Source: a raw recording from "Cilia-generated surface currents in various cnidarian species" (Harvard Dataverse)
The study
Live cnidarians from many groups (including corals, anemones, octocorals, hydrozoans, scyphozoans and cubozoans) were filmed with fluorescent tracer beads to look for water movement along the body surface and any part cilia play in it. There are usually three specimens or colonies per species; no treatments or controls are recorded.

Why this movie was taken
It records specimen #1 of the scyphozoan Sanderia malayensis, probably the small polyp stage (inferred). A concentrated suspension of 1-5 µm beads was applied; when is not recorded. It is a magnified colour-camera video under red fluorescence lighting. Beads are bright dots, clumps or clouds, and discs when out of focus. Cilia are not labelled and no tissue stain is recorded. The animal's orientation is unknown, and other objects may be substrate, dish or tools. The round black border is the edge of the optics. Beads can also move by sinking, leftover flow or the animal's own movements, and can stick in mucus; whole-view shifts and focus or brightness changes can come from the camera or operator. Excerpt: 0-20 s of a 99 s video, 300 frames 0.0667 s apart (every second frame kept), shrunk and cropped; about 1.2 µm per pixel (inferred).

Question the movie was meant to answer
Do beads move along the animal's surface, and if so where, in which direction and how fast?

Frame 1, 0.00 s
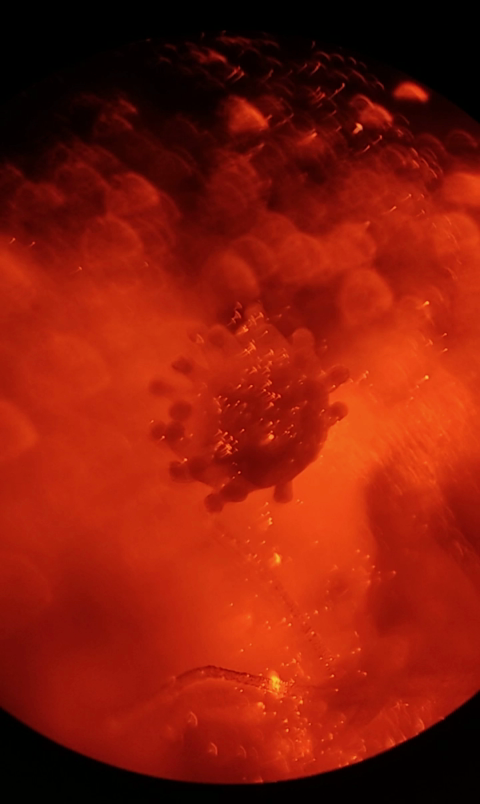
The subject is probably a *Sanderia malayensis* polyp, seen as a dark, lobed body fringed with short, blunt knobs. These knobs are most likely contracted tentacles around an oral disc, although the view does not settle which end faces us and no mouth can be made out. The thin, grainy strands below the body, one straight and one curved, resemble extended tentacles, with the graininess perhaps coming from clusters of stinging cells, but their attachment to this animal is not visible.

A scyphozoan polyp is built from two epithelia separated by mesoglea. Its contractile cells shorten the tentacles and body, nematocytes catch prey, and gland cells secrete mucus. In other cnidarians, ciliated epithelial cells drive water along the surface, carrying particles toward or away from the mouth and thinning the stagnant layer that slows gas exchange. The beads test whether this polyp does the same, since neither cilia nor mucus is labelled.

At this moment the polyp appears partly contracted. Many beads lie over its body, and a bright clump sits at the curved strand, so some may be held in mucus while others are suspended above the tissue. One frame cannot separate stuck, sinking and transported beads; consistent paths close to the epithelium, differing from those in open water, would point to surface-driven flow.

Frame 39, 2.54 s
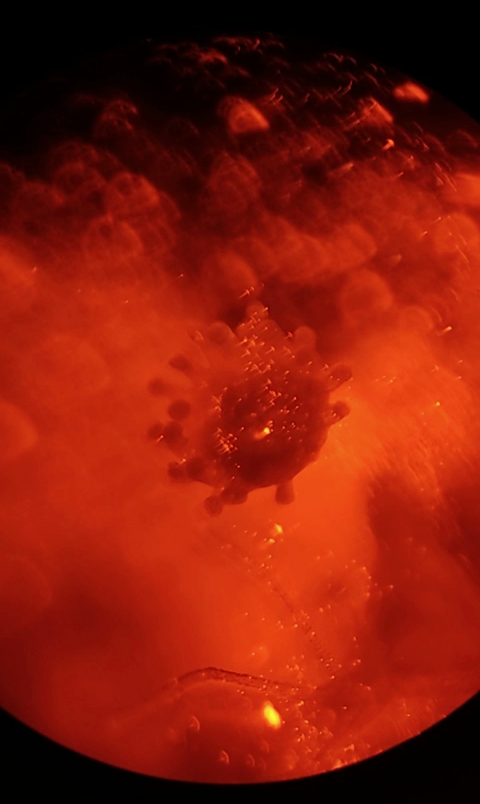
Water is streaming over the polyp in an organised way. Small sharp beads travel inward from the margin by the side knobs across the body, mostly at 10-15 µm/s and up to about 25 µm/s, while others over the far half creep toward the body's middle at about 10 µm/s. Muscle is not visibly stirring this: the knobs keep their shape, and their ring widens by only about 2%, a slow spread too slight to drive it. Beside the side knobs, beads leave along one path and return to the margin along another, outlining a cell about 100 µm across.

A clump below the body travels about 40 µm toward it, while beads around the far knob tip move outward. The bright clump beside the curved strand slides away from the polyp at about 11 µm/s, so it was not fixed in mucus there as I suggested.

Opposing paths beside a nearly still animal rule out a whole-view shift. Cilia beating on the epithelium would explain inward transport close to the body, though leftover flow or convection remains possible, since beads far beyond the opposite margin pass at 15-20 µm/s. The bright clump over the body barely shifts among these moving beads, so it is probably loosely held or in slower water.

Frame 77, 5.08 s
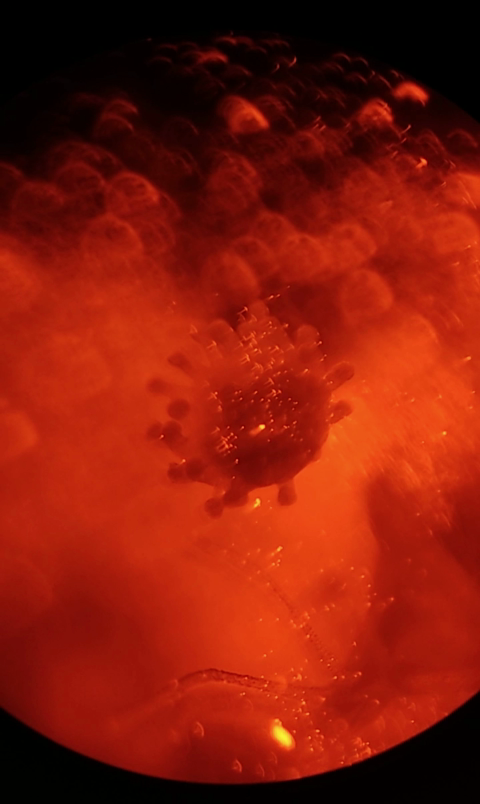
The inward stream over the polyp continues: beads cross from the side-knob margin toward the body's middle at about 15 µm/s, the fastest near 25 µm/s. The animal's own movement stays slight, its ring of knobs having spread by about 3.5% since the start while the view is steady. This could be contracted tissue slowly relaxing, and is far too slow to drive the beads.

The clump approaching from below now reaches the ring of knobs and its path bends: it first heads toward the body, then turns sideways along the margin, averaging about 18 µm/s. Smaller beads beside it turn the same way and move off the body at 8-11 µm/s. Cilia on the epithelium could draw water in and turn it at the surface, but a passive body also deflects passing water, and bead depth is unknown.

Distant beads argue for caution. One clump far beyond the opposite margin travels at about 20 µm/s, as fast as many beads on the animal, and the large clump near the curved strand moves away at about 10 µm/s. The clump over the body creeps at only about 3 µm/s while its small neighbours stream past, so it is probably in slower water or loosely held by mucus.

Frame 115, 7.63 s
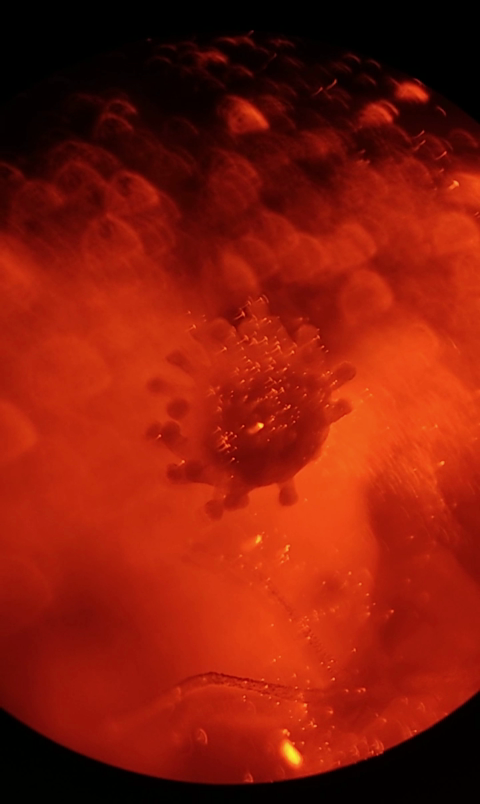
Water turns over in a closed loop against the strand-facing knobs. The clump that had reached the knobs now turns back and moves about 45 µm away from the body at roughly 17-18 µm/s, on the opposite side of the loop from its approach. Small beads fill in the rest: they move outward on the same side, cross over at the outer end, and rise toward the polyp on the other. They move at 12-17 µm/s near the knobs but only 4-7 µm/s at the outer end, about 90 µm away. My earlier suggestion that the clump was being swept along the margin therefore does not hold up.

A loop that is fastest beside the animal is what cilia on the knobs or margin would produce, and in corals ciliary beating creates such vortices and mixes the boundary layer (PMC7200650). Background flow curling past a passive body could also do it, and beads farther out still stream away at about 20 µm/s.

The inward stream over the body also persists, at a median near 16 µm/s, while the bright clump there moves only about 1 µm/s, again suggesting slower water or loose retention, perhaps by mucus. The ring of knobs has now spread by nearly 5%, with no sudden contraction.

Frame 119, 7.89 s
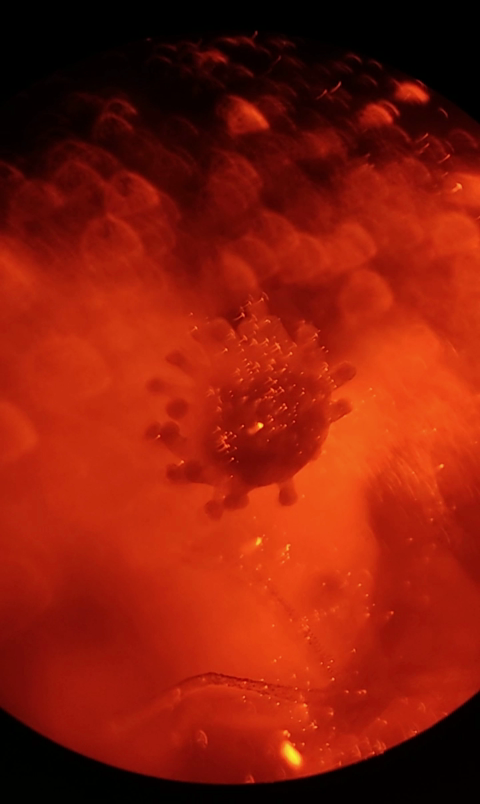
The polyp stays quiet over this quarter second: its knobs keep their outline and spacing, with no twitch of the tentacle or body muscle. The beads over it appear to hold their arrangement mainly because the interval is so short. Over the surrounding two-thirds of a second, more than two-fifths of those on the body and far knobs move faster than 6 µm/s, so the surface stream has not stopped. The row near the body margin does stay put, and is probably attached or lightly held in mucus.

The clump that turned back below the body has shifted only about 3-4 µm farther away, and a bead in the distant stream has moved by a similar amount. Both fit the earlier speeds, so the circulation seems to continue unchanged, though such small steps cannot show whether it is smooth or pulsed. Cilia in other cnidarians typically beat several times or more per second, but they would be too fine to see here, so this frame neither supports nor weakens a ciliary source.

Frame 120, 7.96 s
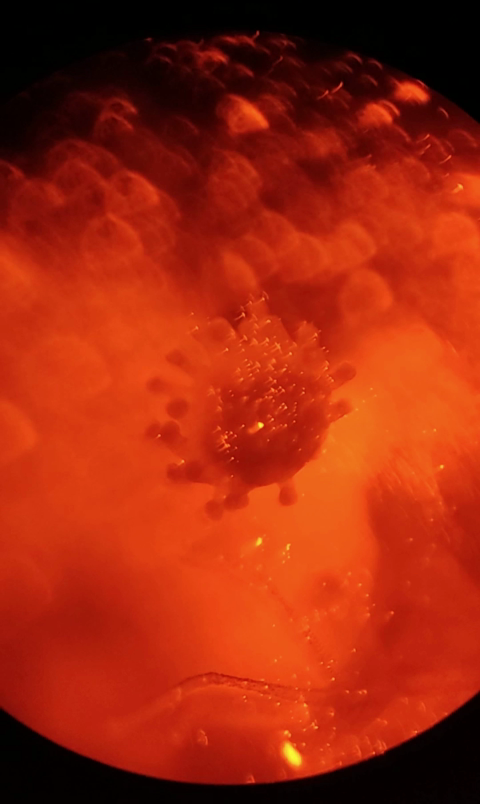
The polyp does nothing detectable in this fifteenth of a second: its knobs keep their outline and spacing, and the beads on the knobs farthest from the strands hold the same arrangement. The whole view brightens together, including tissue, open water and out-of-focus beads, so this is a lighting or exposure change rather than fluorescence from the animal or a new cloud of beads arriving.

The stillness of the beads does not mean the flow has stopped. At the 10-20 µm/s measured earlier, a bead would travel only about 1 µm, roughly one pixel, in this time. Nothing jumps farther than that, which argues against a sudden muscle twitch or a strong burst of water at this moment. Steady flow, whether driven by cilia on the epithelium or by background currents, would look the same, so its source remains open.

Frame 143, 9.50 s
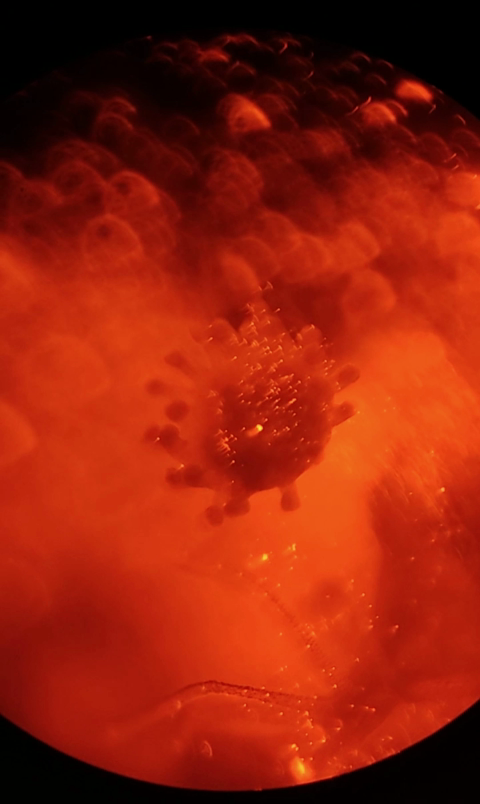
The polyp is still quiet, and the slight outward shift of its knobs together with the strands in the last half second comes mainly from a change in magnification or focus, not from tentacle extension. Water keeps streaming over it: after allowing for that change, beads still cross the body inward from the side-knob margin at about 15 µm/s, and those over the far half move toward the body's middle at about 11 µm/s.

Below the body, the clump that turned back retreats more slowly, at about 8-10 µm/s, while the beads beside it creep toward the polyp. These opposite motions are the two sides of the loop already seen there, although the beads may lie at different depths.

At the far end of the body, beads at the knob tip advance about 15 µm outward, near 10 µm/s, while others beside them slide sideways over the tip toward the next knob. Water therefore curls around this knob rather than simply leaving it. Ciliated epithelium could be turning the water there, perhaps refreshing the boundary layer, but background flow passing the knob would carry them the same way.

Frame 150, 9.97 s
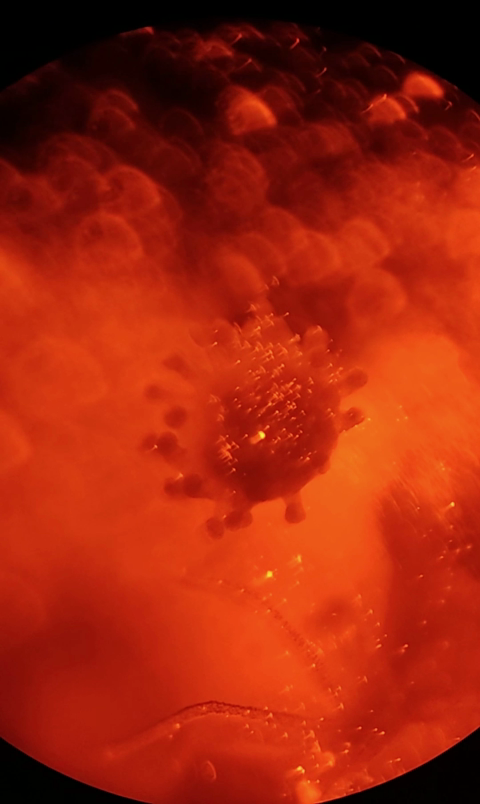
The polyp stays still, with no sign of the tentacle or body muscles contracting. Its knobs spread apart by about 6% in this half second, but the strands also shift and the edge of the optics widens by about 4%, so most of this is a magnification change. The difference may come from depth, and does not show tentacle extension.

Measured against the knobs, beads on the body still run inward from the side-knob margin at about 15 µm/s, and those over the far half still move toward the middle at about 12 µm/s. The surface stream therefore continues through the change of view.

Below the body, the clump still retreats, at a speed too uncertain to give while the image expands, and its neighbour creeps toward the polyp, so the loop there seems to persist. Beads at the far knob move at about 11 µm/s, mostly sideways over the tip rather than straight outward. Cilia on the knob epithelium could be turning this water, but beads of unknown depth cannot exclude background flow past a passive knob.

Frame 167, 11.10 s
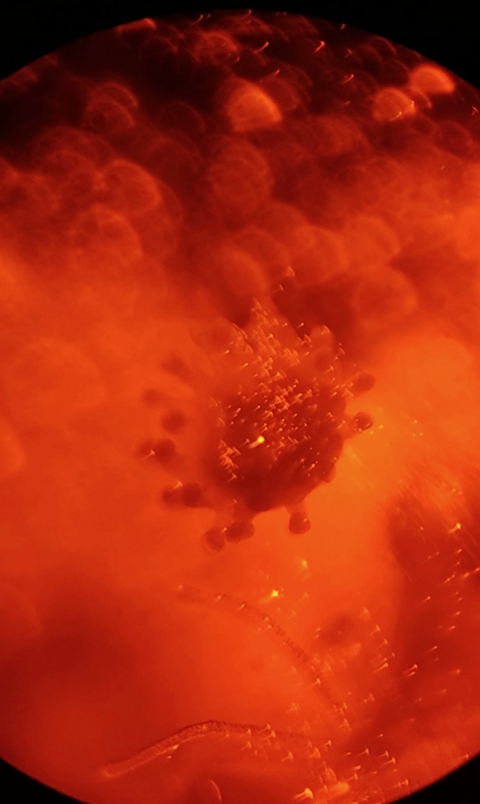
The polyp remains quiet while water slides around its far knobs and across its body. Beads at the far knob tip move at about 12-15 µm/s relative to the animal, mostly sideways along the ring toward the next knob rather than straight outward. Over the far half of the body, beads move toward the middle at about 11 µm/s, and most of the moving beads nearer the centre still run inward from the side-knob margin. Knobs and strands spread together again, so magnification is still changing and no tentacle extension can be read from it.

Below the body, the retreating clump and its approaching neighbour still move in opposite directions, each at a few µm/s, roughly 3-8 µm/s given the changing image, so the loop persists. The bright clump over the body stays with the tissue, probably in nearly still water or held by mucus.

Steady movement in different directions on different parts of the surface is easier to explain by cilia than by one passing current, but beads far beyond the far knob pass at 20-25 µm/s, so background flow remains possible. Sharper focus shows the curved strand as a grainy cylinder with a blunt end, consistent with a tentacle, though still no attachment is visible.

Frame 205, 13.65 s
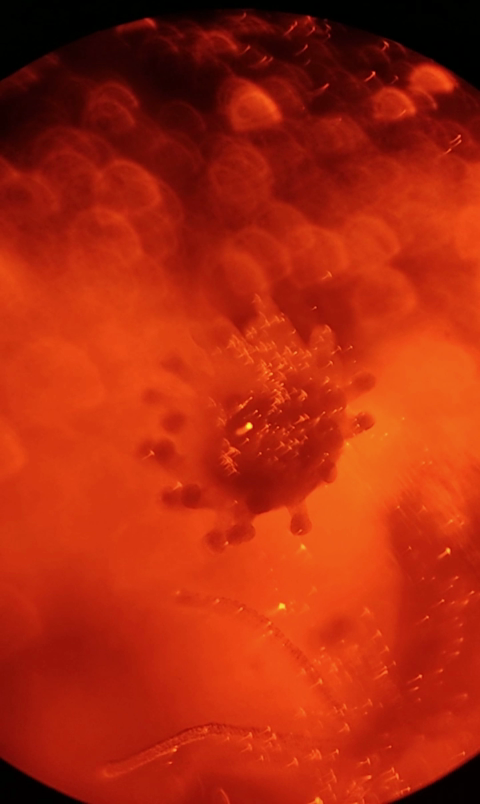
One bright bead clump over the polyp abruptly breaks from its long-held position. It stays with the tissue until about 13.2 s, then shifts roughly 20 µm within the next 0.4 s, averaging about 45 µm/s, well above the 15 µm/s typical of the small beads around it. It leaves broadly in the direction of the inward stream that crosses the body from the side-knob margin. The row of beads near the opposite margin keeps its place, and beads in open water hold their pace, so neither a whole-view shift nor a general surge explains it.

The clump was probably held loosely, perhaps by mucus, and then pulled away by the stream. A small twitch of the underlying tissue, too small to move the outline, could also have pushed it.

Over the lower body a second group of beads is now evident. They are out of focus and move outward toward the strand-facing margin, opposite to the sharper beads, so water over the polyp probably moves in at one level and out at another.

Below the body, the retreating clump continues at about 6 µm/s and its neighbour approaches at about 8 µm/s, now close to a knob, so the loop persists through the sudden event.

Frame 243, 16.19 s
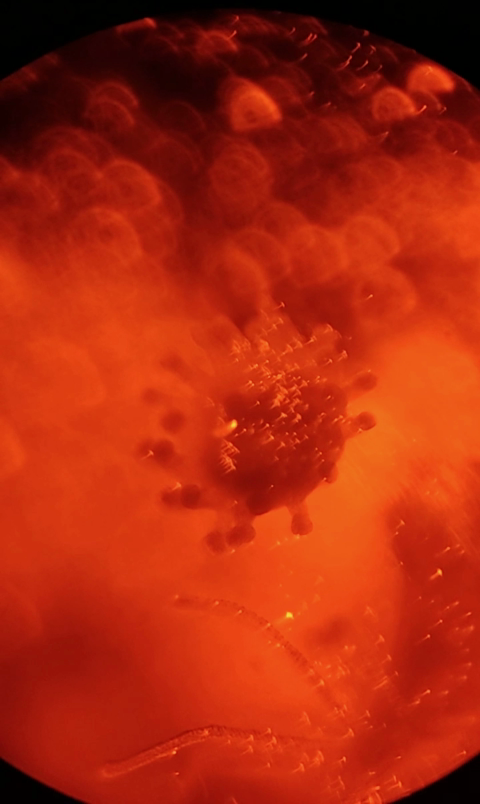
Water over the polyp appears to overturn, moving inward in one layer and outward in another, while the knobs and outline stay nearly still. Sharp small beads keep crossing from the side-knob margin at about 15 µm/s, and blurred beads over the lower body move the opposite way, toward the strand-facing margin. The clump that broke loose passes from the first path toward the second. It slows to about 20 µm/s, curves toward the body margin, drops to roughly 8 µm/s at the turn, then doubles back at 12-15 µm/s, tracing an arc about 20 µm across and blurring as it probably changes depth.

Sustained, curved travel argues against the single muscle twitch I offered earlier. A ciliary eddy above the epithelium fits best with the opposed bead paths, but flow curling past the margin, or a clump swinging on a mucus thread, cannot be excluded. The row of beads just beside it stays in place, probably stuck to the tissue or in mucus.

Below the body, the approaching neighbour comes up to the knob tip at about 6 µm/s and fades, so capture cannot be told from passing out of focus. The other clump retreats at about 5 µm/s.

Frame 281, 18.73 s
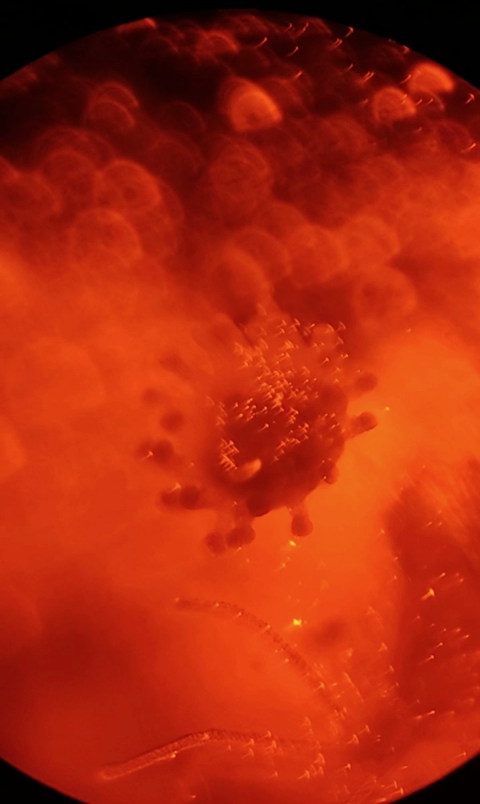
The freed clump now travels outward with the upper or lower return layer over the polyp. It runs past the stationary row of beads and across the body toward the knobs facing the strands, covering nearly 60 µm. It moves at about 18 µm/s at first and 25 µm/s later, smearing as it leaves focus, and other blurred beads over the lower body move the same way. Meanwhile sharp small beads still cross inward at about 17 µm/s. So long a run makes a swing on a short mucus thread unlikely. A ciliated epithelium driving one layer, with the other returning above it, would explain both, although bead depth is not measured. The row beside it still holds, probably attached or in mucus.

Below the body, the bead that reached the lower knob brightens at its tip, turns and backs off at about 5 µm/s along the other side. If it is the same bead, it was not captured but carried round the loop, as the first clump was. Beads on the far side of that loop still rise toward the polyp at 7-8 µm/s, so the opposed flow persists. One bead near a side knob drifts away at about 5 µm/s while the knob stays still.

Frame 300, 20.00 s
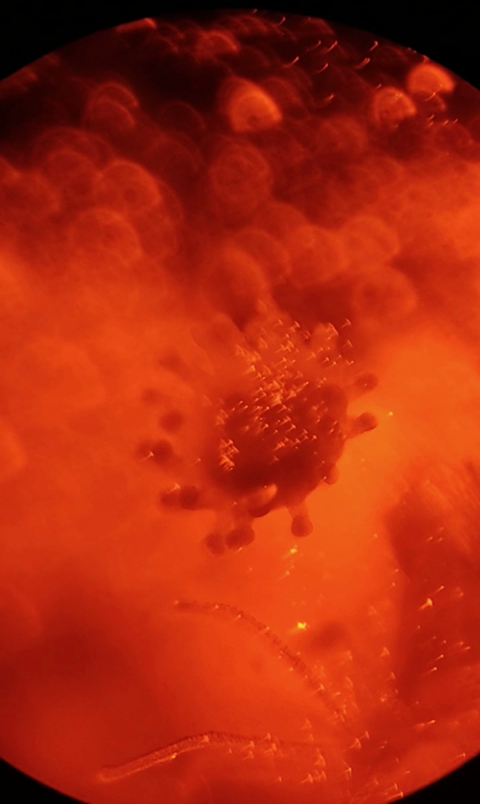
Water still turns over at the polyp's strand-facing side, with some beads leaving and others arriving while the knobs hold still. The freed clump reaches the body margin between the lower knobs, covering about 35 µm at a nearly even 28-30 µm/s. At the same margin a small sharp bead passes the other way, inward over the body at about 45 µm/s, and farther up the disc beads continue to cross inward at about 16 µm/s. Such opposite motion in the same place means the beads lie in different layers. The row the clump left still stays put, probably attached or in mucus.

Below the body, the bead beyond the lower knob recedes at about 8 µm/s and the farther clump moves off at about 5 µm/s, but beads on the other side of the loop still rise toward the knobs at about 8 µm/s. The loop is therefore still present, only slower at these beads than the one followed at the start. A slow drift continues past the side knob.

Steady opposed layers over a nearly motionless animal fit cilia driving water along the epithelium, which would keep renewing the surface layer. Cilia are not visible, and the equally fast flow seen earlier far from the polyp means background circulation may still contribute.

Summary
The subject is probably a contracted *Sanderia malayensis* polyp with short, knob-like tentacles. It made no sudden contraction in 20 s. Its ring of knobs spread by about 5% in the first 9 s, perhaps slow relaxation, far too slow to drive the beads. Most of the larger spreading at 9.5-11 s was a magnification change.

Water streamed over the body throughout. Small sharp beads crossed inward from the side-knob margin at a median of 13-17 µm/s, the fastest at 22-28 µm/s, and beads over the far half moved toward the body's middle at about 10 µm/s. Below the body, beads circulated in a loop against the knobs: a clump approached until about 5 s, turned, and retreated at about 18 µm/s, and a second bead later made a similar turn more slowly. Beads beside the side knobs traced another cell in the first 5 s, and beads slid around the far knob tip. Near 13.2 s a clump over the body broke free, curved, then crossed outward to the margin at 20-30 µm/s among blurred beads going the same way, while the row beside it stayed put.

In corals, epithelial cilia make vortices that mix the boundary layer (PMC7200650). That is the likeliest reading here, but neither cilia nor mucus is visible.

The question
Yes, in projection beads move along the animal. Sharp beads run inward from the side-knob margin across the body at about 15 µm/s in every interval; from about 11 s, blurred beads over the lower body also move outward at about 20 µm/s or more, so there are probably two layers. At the strand-facing knobs the flow is a loop, 12-20 µm/s near the knobs and 4-7 µm/s about 90 µm away in the first 8 s, and 5-9 µm/s later. At the far knob tip beads move at 8-18 µm/s, outward and then sideways.

Ciliary driving is favoured by flow in several directions around a still body, by the loop being fastest beside the knobs, and by a second specimen in this study, in which beads stream along the body and are fastest next to it. It is not proven: bead depth is unknown, beads far from the animal also reach 20-25 µm/s, and no arrested-cilia control was filmed here.

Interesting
First, one clump left while its neighbours stayed (13.65-20.00 s). Patchy adhesion, perhaps mucus, could decide which particles are kept and which are shed. I am confident of the difference in movement but not of its cause. Lectin-labelled mucus and focus stacks would test whether the row is attached and whether the clump ever was.

Second, the knobs stayed short throughout, despite beads nearby, while the flow continued. The polyp may be contracted or disturbed by handling yet still ventilate its surface. The short knobs and continuing flow are clear, but the cause is a guess. Filming before and after adding beads, then offering prey, and repeating with arrested cilia, would separate these.

Third, the curved strand resolves into a grainy, blunt-ended cylinder (11.10-20.00 s). It could be an extended tentacle with nematocyte clusters, and a third specimen in this study has long, blunt-tipped tentacles of that kind. My confidence is low, since no attachment is visible and algae or another organism could look similar. Tracing it through focus and staining nematocyst capsules would identify it.

